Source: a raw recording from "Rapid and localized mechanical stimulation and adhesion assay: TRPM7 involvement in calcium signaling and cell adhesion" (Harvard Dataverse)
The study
The authors vibrate a glass probe on the soft gel beside human umbilical vein endothelial cells (HUVECs) and image intracellular calcium. One series varies the gel coating; the other compares siRNA against the ion channel TRPM7 with non-targeting siRNA.

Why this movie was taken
It is one of many single-field recordings in the siRNA series, collected to compare calcium signals between treatments; it was not chosen for what it shows. Cells received TRPM7 siRNA 2 days earlier and sit on a fibronectin-coated 20 kPa polyacrylamide gel at 37 C. Left: DIC. Right: same field, YPet/ECFP ratio of the Cameleon FRET sensor (higher = more calcium), log colours: blue <=1.5, cyan 2.0, green 2.7, yellow 3.7, red >=5. Brightness follows sensor fluorescence; colour in dim areas is unreliable. 40x widefield, about 0.4 µm per pixel (inferred). 21 unevenly spaced frames over 509 s: every 30 s to 120 s, then 210, 214, 219, 229 to 269 every 10 s, then every 30 s. The stimulus (about 207 Hz, probe about 6 µm from the cell edge) fell in the 120-210 s gap, between frames 5 and 6; it was not filmed and the probe position was not logged. No bleach or drift correction.

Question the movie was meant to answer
Does the calcium ratio differ before and after the probe vibration in a TRPM7 siRNA-treated cell, and if so when and where?

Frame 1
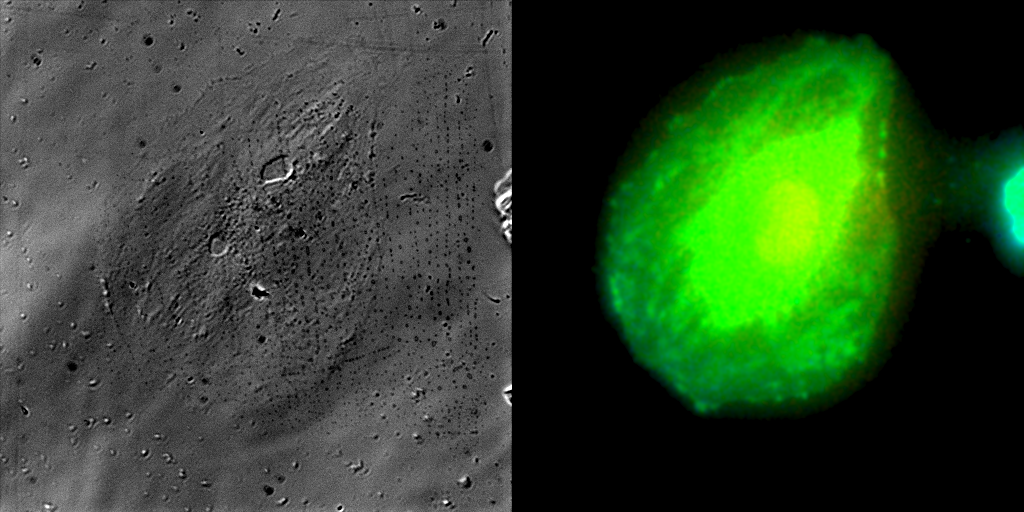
The subject is a single endothelial cell, spread more than 100 µm across a fibronectin-coated gel. Its integrins grip the fibronectin and link it to the actin cytoskeleton, so gel movement can pull on the cell. In earlier work on vibrated HUVECs, such force let calcium in through stretch-activated channels, and a cell-wide signal needed further release from the ER through phospholipase C and IP3 (PMC3203865). Pumps in the ER and plasma membrane then restore the low resting level. TRPM7, a calcium- and magnesium-permeable channel fused to a kinase, is one candidate force-sensitive entry route. The siRNA should have reduced it, though nothing here shows how far. The coming vibration asks whether the cell can still raise calcium.

Now, before the stimulus, the cell appears intact and well attached: it is flat, with a thin margin and a granular, organelle-rich centre containing two vacuole-like bodies. Cameleon reports a ratio near 3.0 through much of the cell body, about 3.3 over a central oval that is probably the nucleus, and about 2.6 to 2.8 along much of the margin. That gradient may partly reflect cell thickness, background or the sensor's nuclear environment rather than calcium. No discrete hotspot stands out, but one frame cannot establish a steady baseline. A rounded neighbouring cell, only partly in view, has a lower ratio, about 2.3.

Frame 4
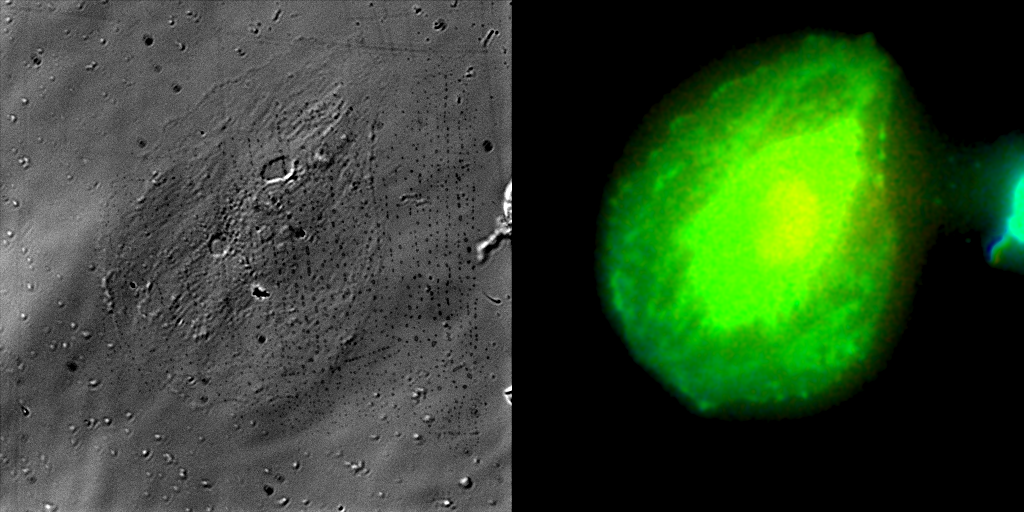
The endothelial cell keeps its resting calcium close to steady before the stimulus, so pumping and leak appear nearly balanced. Over the first 90 s Cameleon shows no spike, wave or lasting hotspot. The ratio does creep up by about 3%, almost equally over the presumed nucleus, cell body and margin. A cell-wide creep could be a slow calcium rise or a drift in the sensor. YPet usually bleaches more readily than ECFP, which would lower the ratio, so simple bleaching is an uneasy explanation. The cell outline holds, suggesting stable adhesion. TRPM7 knockdown has therefore not visibly destabilised this cell's baseline, though a brief transient between frames would be missed.

The rounded neighbour is more mobile. Between 60 and 90 s, a knobbly projection about 16 µm long comes into view. At 60 s a thin process lies along the neighbour's flank, so this is probably a loosely attached part swinging outward, or a bleb-like protrusion, rather than actin-driven growth. The abrupt ratio contrast at its tip probably reflects movement between the two sensor exposures rather than local calcium. The main cell shows no accompanying response.

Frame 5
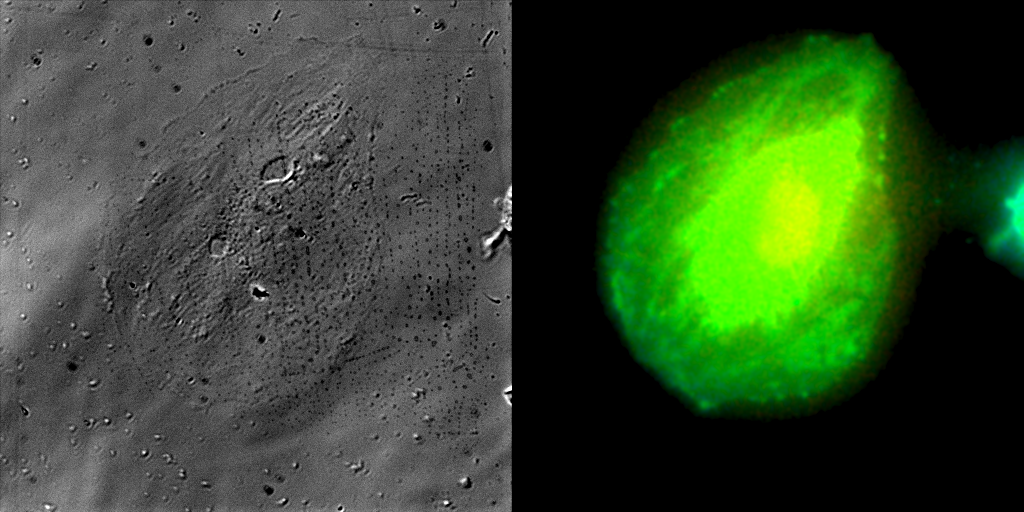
The endothelial cell still holds its resting calcium without a spike or wave, so entry and leak remain nearly matched by pumping. Between 90 and 120 s Cameleon's ratio creeps up about another 1%, again over the cell as a whole. A local calcium release from the ER would normally rise and fall within seconds to tens of seconds and start at one site, so this diffuse creep is not such an event; a slow change in resting calcium or in the sensor fits better. The unchanged outline suggests that the cell's grip on the fibronectin is stable. Any later response should be judged against this gently rising baseline, in which no part of the cell departs from the rest.

The rounded neighbour keeps moving: its projection shortens to about 12 µm and shifts, and a small knob appears at the cell's edge. The sharp ratio contrast at the projection's tip has gone, supporting the earlier view that it came from movement rather than local calcium. The main cell again shows no accompanying response.

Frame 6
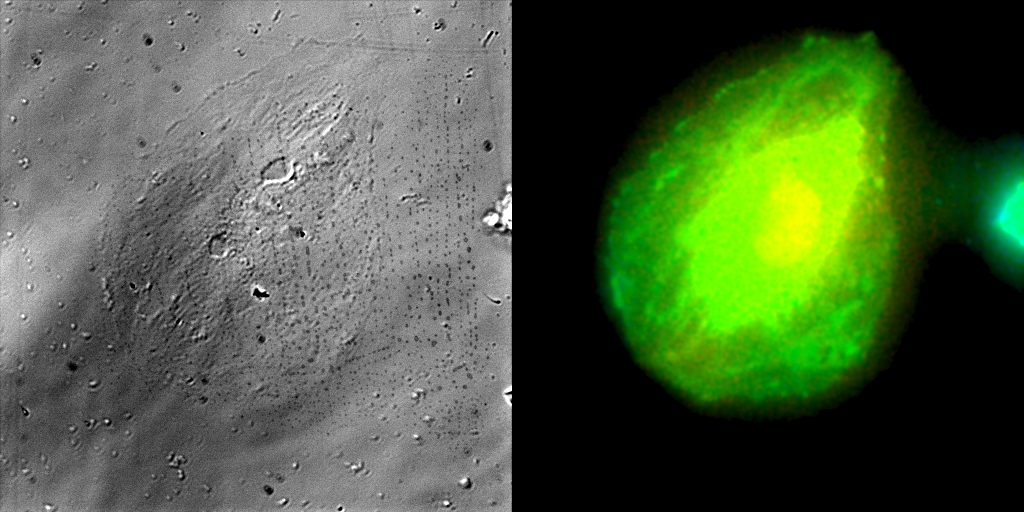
The endothelial cell has responded locally: between 120 and 210 s, across the vibration, calcium probably rises at one stretch of its margin, on the side farthest from the neighbour. Cameleon's ratio there climbs from about 2.6 to 3.1, a 20% gain, over a patch of roughly 750 µm², while the presumed nucleus, cell body and other margins gain only 3 to 5%, as the earlier creep would predict. Small particles on the gel just beyond this margin have been displaced into a cluster while most others on the gel kept their places, so the probe probably touched there. A rise confined to the cell edge beside the deformed gel fits calcium entry through force-sensitive channels near the pull.

Its onset and true peak lie in the unfilmed gap, and the margin is thin and dim, so its size is approximate. A general refocus would not raise one patch alone. The pointed tip of that margin has drawn in by about 2 µm, while the rest of the outline holds, so local deformation or a small contraction accompanies the signal without general detachment.

The neighbour, on the opposite side, shows its projection rounded into a knobby mass, with almost no change in ratio.

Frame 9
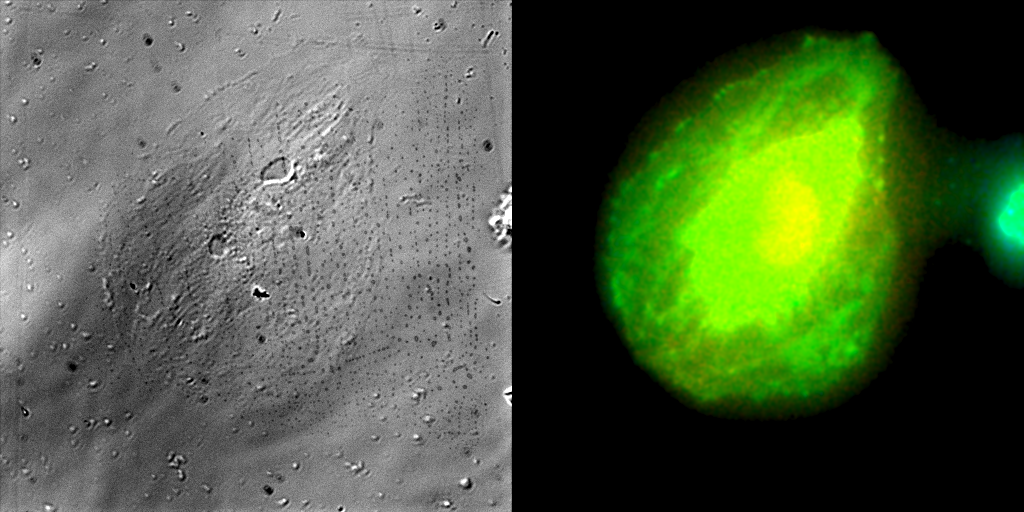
The endothelial cell's local calcium signal is still developing from 210 to 229 s: it strengthens, spreads inward and along the margin, and begins to fade. At its focus, Cameleon's ratio goes from about 3.1 at 210 s to nearly 3.3 at 214 and 219 s, then back to about 3.2 at 229 s. The raised area grows from roughly 750 to 1,160 µm², and its front along the margin advances from about 22 to 36 µm from the focus in 9 s. That is near 1.5 µm/s, slower than a typical regenerative ER calcium wave and compatible with buffered calcium diffusing from an entry site; some ER release cannot be excluded.

The presumed nucleus and most of the cell body stay almost flat, so the signal does not become cell-wide. In earlier HUVEC work, blocking phospholipase C or emptying ER stores left mainly local responses (PMC3203865), so weak ER amplification is one explanation for this pattern. A gentle stimulus is another. A local rise also shows that the cell, despite TRPM7 siRNA, can still respond to the gel's movement. The cell stays spread.

The neighbour's knobby protrusion draws back a few micrometres, perhaps a bleb retracting.

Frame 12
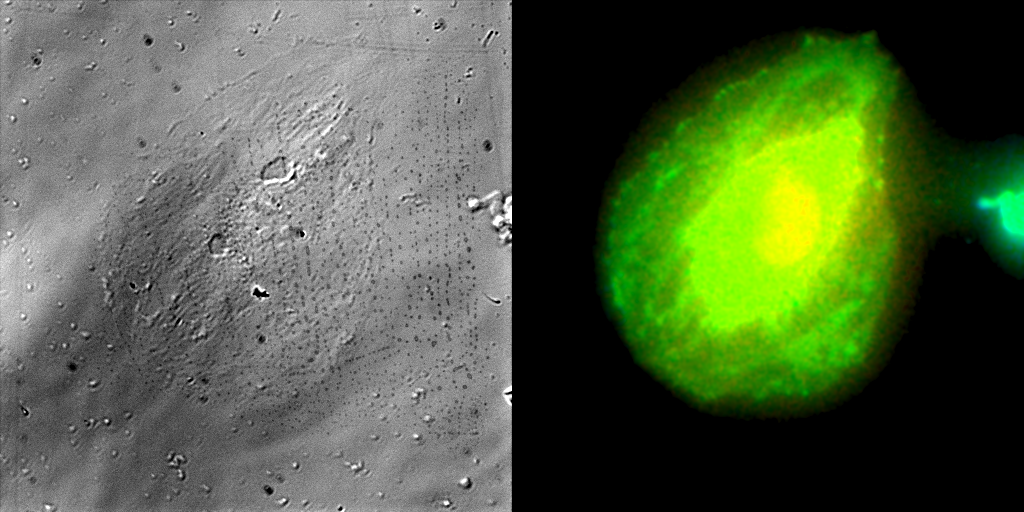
The endothelial cell is now clearing its local calcium signal. From 229 to 259 s, Cameleon's ratio at the responding margin falls from about 3.2 to 3.1 while the rest of the cell rises slightly, so the patch's excess over its own baseline shrinks from about 15% to 11% and its area from about 1,130 to 740 µm². Pumps in the plasma membrane and ER, together with calcium spreading into the cell, would give such a decline. The focus fades most while the margin further along holds its smaller gain, which fits spreading.

Separately, the presumed nucleus and cell body creep up by about 2%. Frames now come every 10 s instead of every 30 s, yet the creep per second stays near its pre-stimulus pace rather than speeding up with the extra exposures. It therefore follows time more than light dose, which argues against bleaching and leaves a slow calcium rise or another sensor drift. The outline and vacuole-like bodies stay put, apart from slight further withdrawal of the tip at the responding margin.

The neighbour pushes out a new narrow protrusion, starting as a nub at 239 s and reaching roughly 14 µm by 259 s. That is fast for actin polymerisation, so a bleb-like extension or a loose process swinging into view is likelier. The low ratio at its moving tip probably comes from motion between sensor exposures.

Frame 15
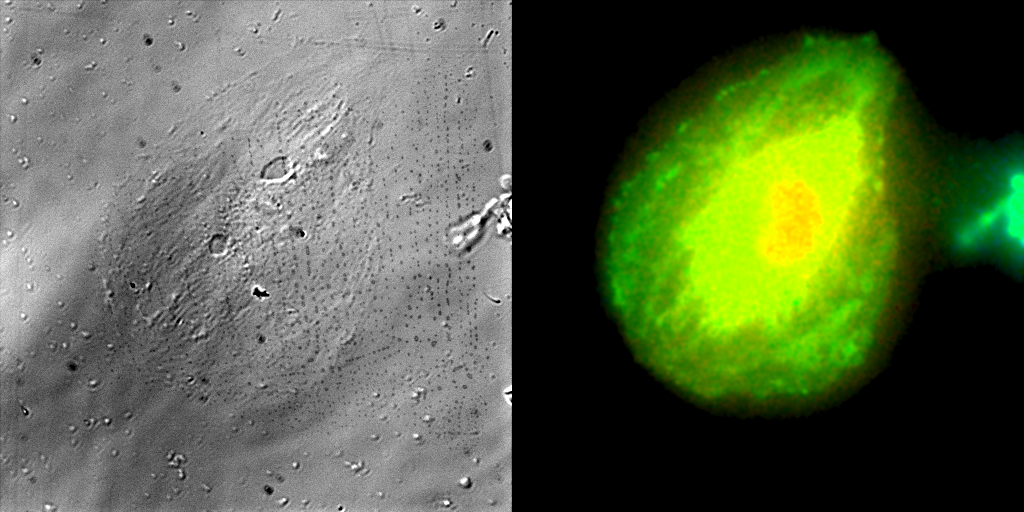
The endothelial cell keeps a weak remnant of its local calcium signal while its slow, cell-wide rise continues. From 259 to 329 s the responding margin's excess holds near 10 to 11%, having lost about half of its peak, so clearance has slowed or a little entry persists there. Cameleon's ratio climbs steadily to about 3.8 over the presumed nucleus and 3.4 in the cell body, each up about 4%, with the margins up about 2 to 3%.

Nucleus and cell body rise in proportion, as expected if calcium passes freely through nuclear pores; in neurons, calcium crosses the nuclear envelope without a detectable barrier (PMC1950097). A proportional rise is also what a sensor-wide drift would give, so it does not settle the cause. No second spike or wave appears.

The neighbour's process lengthens from about 14 µm to about 19 µm by 269 s and 28 µm by 299 s, then pivots and reaches about 32 µm. Its far end swells and goes out of focus as it swings, which suggests that it is not anchored to the gel. It does not visibly touch the main cell, whose facing margin shows no local response.

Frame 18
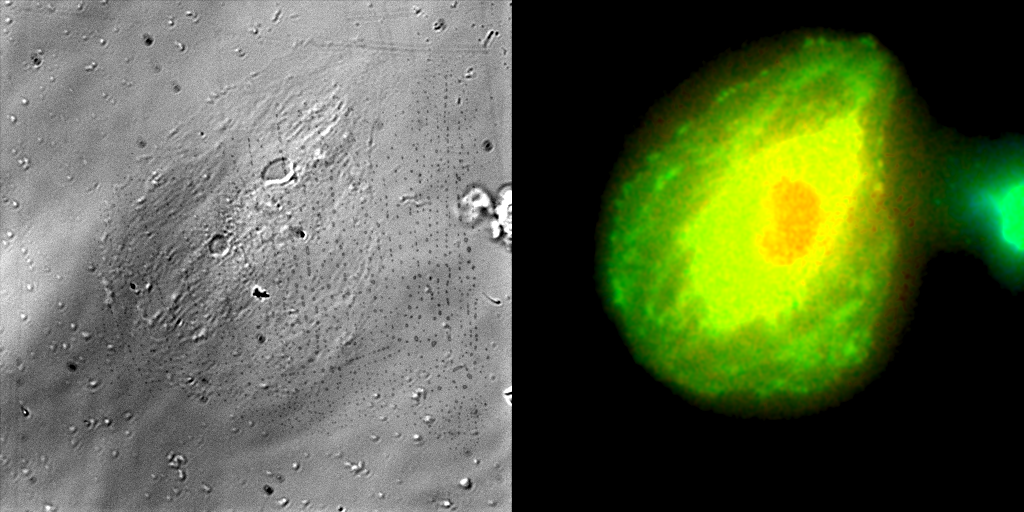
The endothelial cell goes on dissipating its local calcium signal, about 3.5 minutes after the first post-stimulus frame. From 329 to 419 s the responding margin's excess falls from about 11% to 7%, and the area still raised shrinks from about 750 to 130 µm². The margin's own ratio slips slightly while the rest of the cell rises, so the patch is blending back into its surroundings as pumps and diffusion even out the difference.

The cell-wide rise continues but slows: Cameleon reaches about 3.9 over the presumed nucleus and 3.5 in the cell body, with most margins also up about 2 to 4%. The rounded neighbour goes from about 2.4 to 2.5, mostly in one step between 329 and 359 s as its shape changes, so the two cells do not clearly share one drift. A slow rise in resting calcium and a sensor drift both remain possible.

The neighbour's long process shortens from about 32 to 18 µm within 30 s, then gathers into a rounded, knobby mass. Retraction or folding of a weakly anchored process would explain this. The main cell's vacuole-like bodies and most of its outline hold, so general adhesion appears intact, although the tip at the responding margin has drawn in a little further.

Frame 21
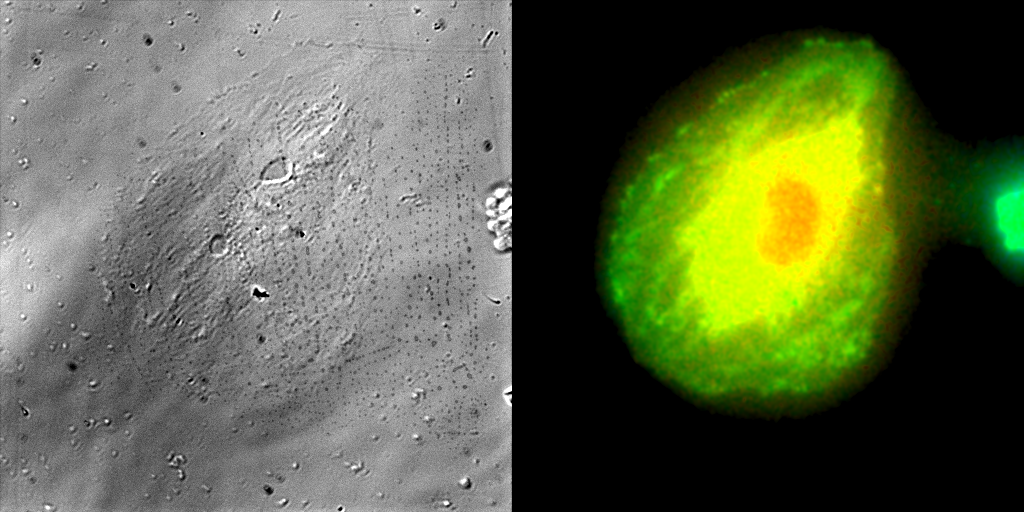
The endothelial cell ends the recording with its local calcium signal almost gone and no second spike or wave. From 419 to 509 s, ending about five minutes after the first post-stimulus frame, the responding margin's excess falls from about 7% to 4%, and only a trace of raised area remains. A signal that begins beside the disturbed gel, peaks within seconds of resumed filming and is then cleared over minutes behaves like a vibration-evoked calcium response, although its onset was not filmed.

The cell-wide rise is now slow, about 2%, bringing the presumed nucleus to about 4.0 and the cell body to nearly 3.6. It began before the stimulus and has no single site, so it is a separate process, either a gradual gain in resting calcium or sensor drift. One cell cannot show how much TRPM7 loss shaped the response.

The neighbour's knobby mass draws back between 449 and 479 s, leaving a cluster of rounded lobes. Such blebbing probably reflects contractile cortex and weak attachment, possibly cell stress. The main cell stays spread with its vacuole-like bodies in place, so adhesion is largely intact; only the pointed tip at the responding margin ends about 5 µm inside its starting position.

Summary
This endothelial cell grips fibronectin on soft gel through integrins, so gel movement can load its cytoskeleton. In vibrated HUVECs generally, stretch-activated channels admit calcium, ER release through IP3 can make the signal cell-wide (PMC3203865), and pumps restore rest. TRPM7 is one candidate channel; its remaining level here is unknown.

From 0 to 120 s the cell was quiet apart from a creep of about 4 to 5%. At 210 s, after the unfilmed vibration, one patch of margin, farthest from the neighbour and beside displaced gel particles, had risen 20% while the rest gained 3 to 5%. The patch peaked at 214 to 219 s, spread over about 1,160 µm², lost about half its excess by 299 s and was nearly gone by 509 s. Meanwhile the whole cell rose slowly: the presumed nucleus from 3.3 to 4.0 and the cell body from 3.0 to 3.6 over the recording. The cell stayed spread, but the tip of the responding margin drew in about 5 µm. A rounded neighbour repeatedly extended and withdrew knobbly processes.

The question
Yes, the ratio differs, in two ways. The likely vibration response is local: about 2.6 at 120 s, 3.1 at 210 s and nearly 3.3 at 219 s at one margin, then a decline over minutes. The displaced gel particles suggest that the probe touched just outside it. The slow cell-wide rise is different: it was present before the stimulus and continued at a similar pace across the gap, so the vibration need not have caused it.

The onset and any brief larger or cell-wide transient before 210 s were missed. Two other TRPM7 siRNA cells in this dataset gave stronger local-to-broad responses, and a non-targeting cell gave a similarly local one, so this single cell cannot assign the size or reach of its response to TRPM7 loss.

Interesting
1. The response stays local. Its front moves about 1.5 µm/s, which suggests entry plus buffered diffusion with little ER amplification. In stem cells TRPM7 supports force-induced ER release (PMC4337650), so knockdown is a possible reason, but a weak stimulus is as likely. I am confident of the local rise, not of its cause. Test with logged probe positions, filming through the stimulus, calcium-free medium, an IP3-pathway blocker and blinded comparison with non-targeting cells.

2. The slow cell-wide rise may be real calcium loading. It follows elapsed time rather than number of exposures, YPet bleaching should lower the ratio, and five other cells stayed level or fell before stimulation. Sensor or pH drift remains possible. Confidence is low. Test with unstimulated cells, a calcium-insensitive sensor and calcium-free medium.

3. The neighbour extends a process to about 32 µm by 329 s, pivots it, and ends as rounded lobes by 479 s. This probably means contractile blebbing or poor adhesion, possibly stress; a knockdown effect is speculative. Test with blebbistatin, viability dyes and blinded comparison with non-targeting siRNA.

